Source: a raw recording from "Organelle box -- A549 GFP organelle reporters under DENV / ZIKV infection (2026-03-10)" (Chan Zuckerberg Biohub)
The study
Live A549 human lung adenocarcinoma cells, each well carrying one GFP-tagged organelle marker, were imaged in 3D every 6 h on a spinning-disk confocal in two uninfected wells, a Dengue-virus well and a Zika-virus well. For this marker there are 16 Dengue, 16 Zika and 29 uninfected fields.

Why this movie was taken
It is one field of many from the Dengue well (C5), collected so a marker can be compared across conditions and time; it was not chosen for what it shows. Left panel: GFP-tagged G3BP1, a marker for stress granules, as a maximum projection that may not span the full cell depth (gamma 0.7, fixed contrast; the brightest parts can saturate). Right panel: label-free phase of the same field, one plane. Scale 0.353 µm per pixel. Four frames, at 0, 6, 12 and 18 h after the first frame; filming began a few hours after virus was added, exact delay and dose not given. No channel reports which cells are infected. Cells can move, divide or detach unseen between frames. Bleaching, drift and focus are uncorrected, and fields of one well may overlap.

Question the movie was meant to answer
Do the distribution and brightness of G3BP1, and the number and shape of the cells, change over 18 h in the Dengue well, and does any change differ from uninfected wells?

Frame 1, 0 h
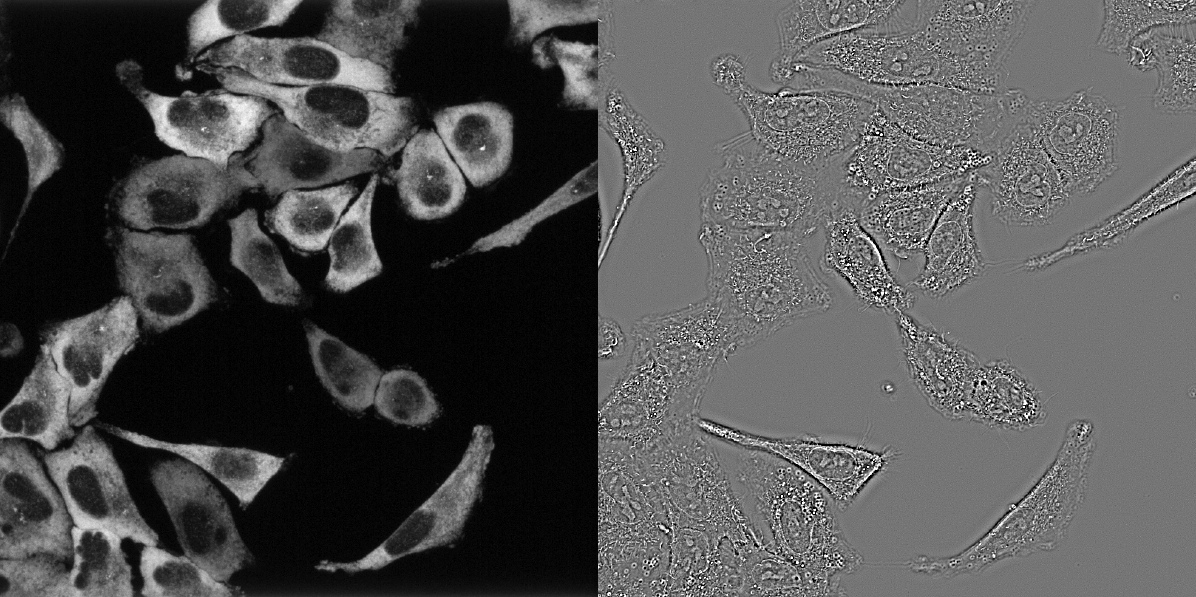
These A549 cells are at baseline, with G3BP1 dispersed through the cytoplasm and no field-wide stress granule response. G3BP1 is an RNA-binding protein that normally stays soluble. When translation initiation stalls, for example after the sensor PKR detects double-stranded viral RNA and eIF2α is phosphorylated, untranslated mRNA is released from polysomes and G3BP1 condenses with it into granules. Dengue virus replicates on ER membranes and makes such RNA, but in other work flaviviruses often block granule assembly, and dengue's noncoding RNA binds G3BP1. Diffuse G3BP1 therefore cannot tell an uninfected cell from an infected one that is suppressing the response.

Here G3BP1 fills the cytoplasm smoothly and is largely excluded from the nuclei, several of which are lobed or indented. Several cells hold one or a few tiny bright spots, some curved, beside the nucleus. Their low number and position fit poorly with a typical response of many scattered granules; they may be protein gathered near the centrosome or Golgi, or autofluorescent vesicles. G3BP1 level differs severalfold between neighbours, probably from unequal expression or cell thickness. Most cells are spread and attached, in clusters with open substrate between them, some elongated with trailing tails, so overt cell death is not widespread.

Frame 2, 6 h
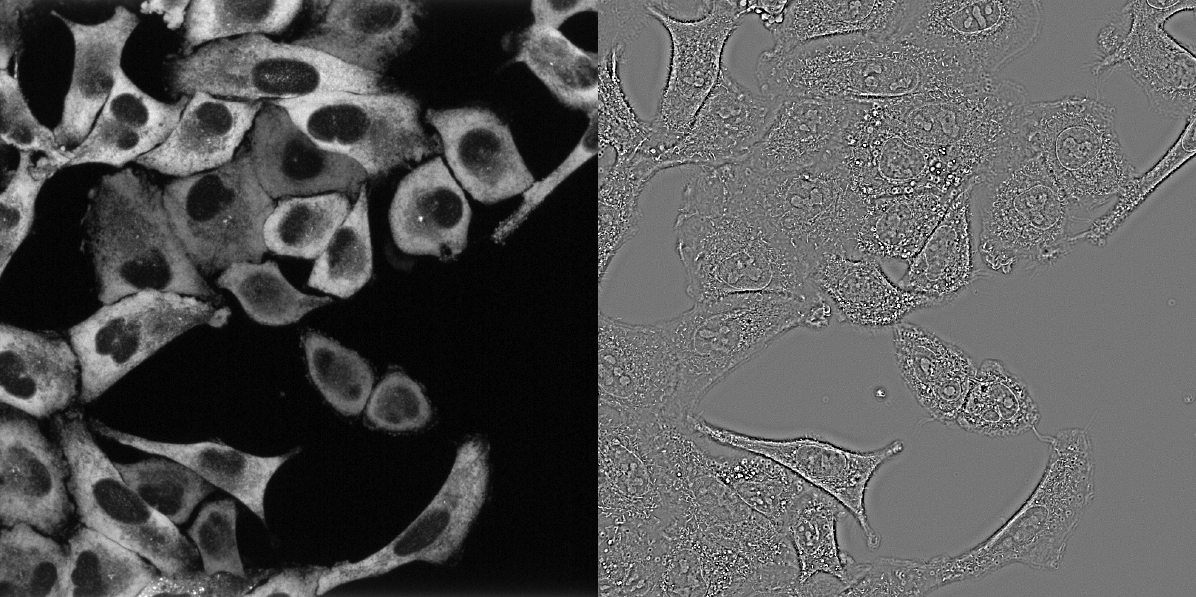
Six hours on, nearly all cells still keep G3BP1 soluble while they migrate and rearrange, but one cell has begun to condense it. That cell, newly in view and partly cut off by the lower edge of the field, carries a crowd of bright granules of mixed size through its cytoplasm, the first response here that resembles granule assembly. Its immediate neighbours stay smooth, so the trigger acts cell by cell and not through the shared medium alone. Viral RNA sensed in an early infected cell is a plausible cause, but nothing here reports infection, and other cells suppressing assembly would look the same as uninfected ones. A brief wave of granules between frames would also be missed.

Elsewhere the few tiny specks persist beside nuclei, often within a zone where diffuse G3BP1 is dimmer. Organelles such as the Golgi probably displace cytosol there, which supports a link between those specks and that region rather than stress granules.

The main change is motility: bright cells now occupy the formerly open substrate at the upper left, and cells in the central cluster have spread or shifted against their neighbours. Migration from outside the field probably supplies many of the newcomers, though unseen divisions could contribute. One newcomer has two unequal nuclear profiles, perhaps from a faulty division. Cells remain attached, without widespread rounding.

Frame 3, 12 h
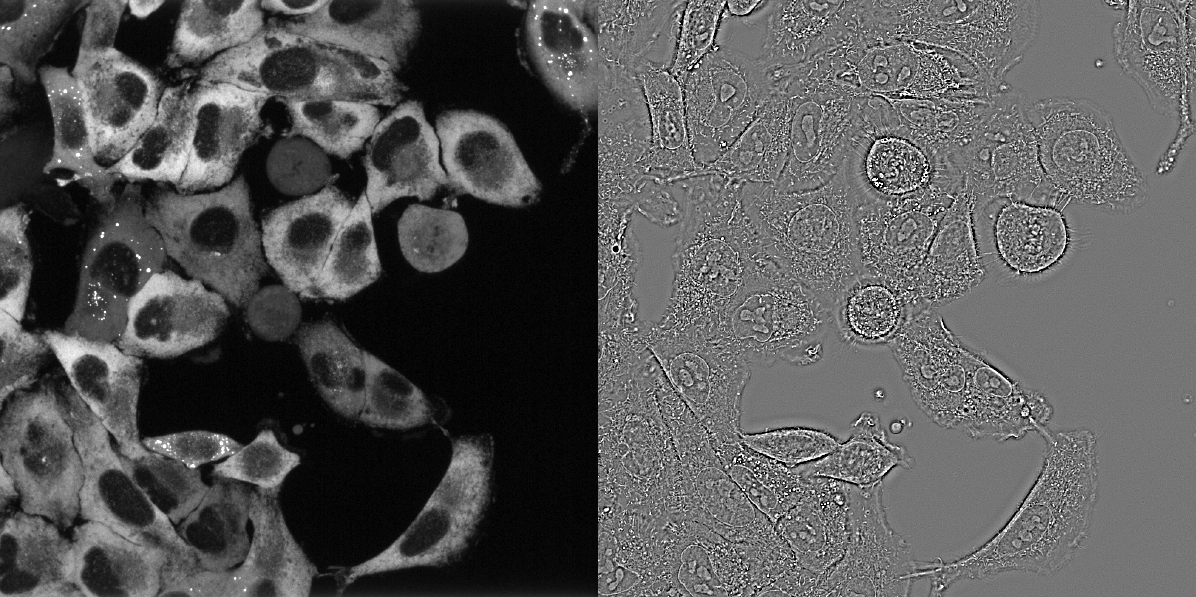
A larger minority of cells have now condensed G3BP1 into granules, where only one cell at the field's edge had them at 6 h. About six cells carry bright puncta through smooth cytoplasm, including one at the left of the central cluster, one at the upper right edge and a slender cell beside the lower open space; two of the six hold only a handful. Immediate neighbours stay diffuse. Typical puncta are about 1 µm across or less. The left cell, probably the dim one seen there at 6 h, is somewhat dimmer between its puncta. Recruitment from the soluble pool may contribute, but the puncta hold only a small part of the cell's light, so thinning or lower expression is at least as likely. Its tight group of tiny spots beside the nucleus may be something else, such as vesicles.

This cell-by-cell onset suggests a local trigger, plausibly viral RNA in some infected cells. It could act through PKR, giving stress granules, or through RNase L, whose RNA cleavage produces separate G3BP1-containing bodies that do not need PKR [PMC11234502]; G3BP1 alone does not tell them apart. No marker shows which cells are infected, so other stress remains possible.

Three cells have rounded up, with smooth outlines and G3BP1 spread evenly without a large dark nucleus; at least two show small dark figures where chromosomes would lie, and retraction fibres still reach the substrate. They are probably in mitosis, after nuclear envelope breakdown, rather than dying. One stands where a dim, spread cell sat at 0 and 6 h, and keeps that cell's low G3BP1 level.

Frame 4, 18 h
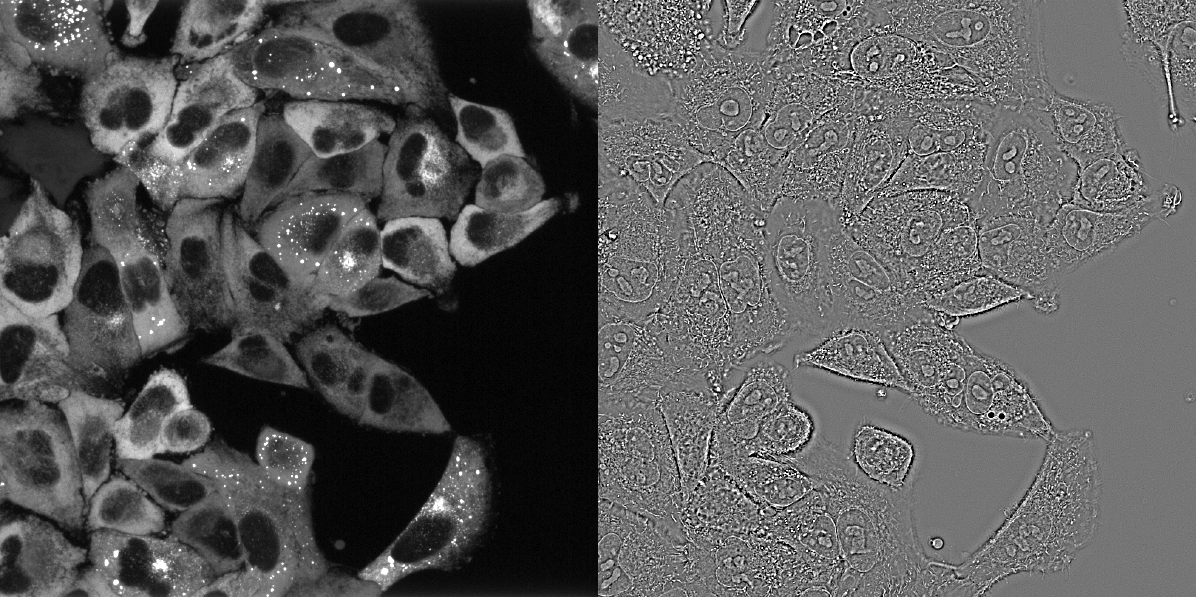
The granule response has spread: roughly ten cells now hold discrete bright G3BP1 puncta, against about six at 12 h, and punctate spots per cell area have about doubled. Three cells that kept their places show that condensation happened within this interval. The elongated cell at the lower right was smooth at 12 h and now carries scattered granules plus a bright perinuclear mass. Two adjoining central cells, diffuse at 0, 6 and 12 h, have switched too: one has puncta ringing its nucleus, the other a dense perinuclear cluster with scattered puncta. The staggered onset fits infected cells crossing a threshold of viral RNA at different times. In other work on A549 cells, dengue virus type 4 raised PKR-dependent eIF2α phosphorylation only after 12 h, peaking near 24 h [PMC10653888]. Uninfected fields followed for the same 18 h became similarly crowded without such granular cells, so density or repeated imaging alone is an unlikely cause.

A second population, fine specks packed beside the nucleus, also appears in more cells, in some of them together with scattered granules; it may be vesicles, Golgi-area material or another kind of G3BP1 body. The dim granular cell at the left of the cluster may now have lost its scattered puncta while keeping such a group, which would suggest reversible granules, if it is the same cell.

None of the three rounded cells remains round there. Two adjoining cells with the same low G3BP1 level now occupy the place of the dim rounded one, and small, spread cells lie near the rightmost one. Both fit completed mitosis, though division was not seen. Most cells remain attached, so granule assembly is not accompanied by widespread death.

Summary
G3BP1 is a soluble RNA-binding protein that condenses with untranslated mRNA when translation initiation stalls. At 0 h it was smooth in the cytoplasm and mostly out of the nuclei, apart from a few specks. At 6 h one cell at the lower edge was full of granules while the rest stayed smooth, migrated and filled open substrate. About six cells held bright puncta at 12 h and roughly ten at 18 h, beside neighbours that stayed diffuse. The best-tracked cases are the elongated lower-right cell and two adjoining central cells, all smooth through 12 h and granular at 18 h. Reports on dengue disagree: in Huh7 liver cells infection suppressed stress granules and eIF2α phosphorylation [PMC5225315], but in A549 cells dengue virus type 4 raised PKR-dependent eIF2α phosphorylation late, near 24 h [PMC10653888]. Flaviviruses can also trigger RNase L, which forms separate G3BP1-containing bodies without PKR [PMC11234502]. The staggered onset probably reflects infection reaching a threshold at different times, but which pathway acts is not shown. Three cells were round at 12 h with G3BP1 evenly distributed, probably in mitosis, and were no longer round there at 18 h; two cells of matching low G3BP1 level then lay where one had been. Most cells stayed attached, so no widespread death accompanied the granules.

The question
Partly answered. G3BP1 distribution changed in a growing minority of cells: none at 0 h, one at 6 h, about six at 12 h and ten at 18 h. Distinct spots rose from about 1 to 7 per 1000 µm² of cell area. A second Dengue field showed the same onset, from one granular cell at 6 h to several later. Four uninfected fields, from two wells, stayed below 1 spot per 1000 µm² throughout and showed no granular cell, so the granules do differ from these controls. Both Dengue fields come from one well, so a well effect is not excluded, and no marker identifies infected cells. Typical brightness did not clearly differ: median cell signal fell about 10% here and 3 to 10% in the uninfected fields, which fits bleaching or spreading. Cell-covered area grew from about 45% to 70% of the field, and also rose in the uninfected fields, so infection did not visibly stop migration and growth. Most cells remained spread, with rounding confined mainly to 12 h.

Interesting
1. Puncta take two forms: scattered cytoplasmic granules, and fine specks packed beside the nucleus (12 and 18 h), sometimes in one cell. The second may be vesicles or Golgi-area material, granules near viral replication sites, or one of the forms may be RNase L-dependent bodies. The difference is fairly clear, its meaning is not. Test: compare PKR-knockout and RNase L-knockout cells, and stain for TIA1, eIF3, Golgi, lysosomes and double-stranded RNA.

2. The isolated central pair had a distinct border at 0 and 6 h, a thin one at 12 h and only a faint trace at 18 h. Each cell already held more than one nuclear profile at 6 h, so several nuclei in the shared outline do not show fusion; the cells probably flattened and overlapped. Low confidence. Test: frequent imaging with a membrane marker, and mixing cells of two labels.

3. At 18 h the granule-rich upper-left cell also has unusually coarse phase texture. Vacuoles or lipid droplets may accompany its stress, but a central cell full of refractile vesicles at 0 and 6 h had smooth G3BP1, so the link is weak. Low confidence. Test: score texture against granules across fields, with ER and lipid dyes and viral antigen staining.

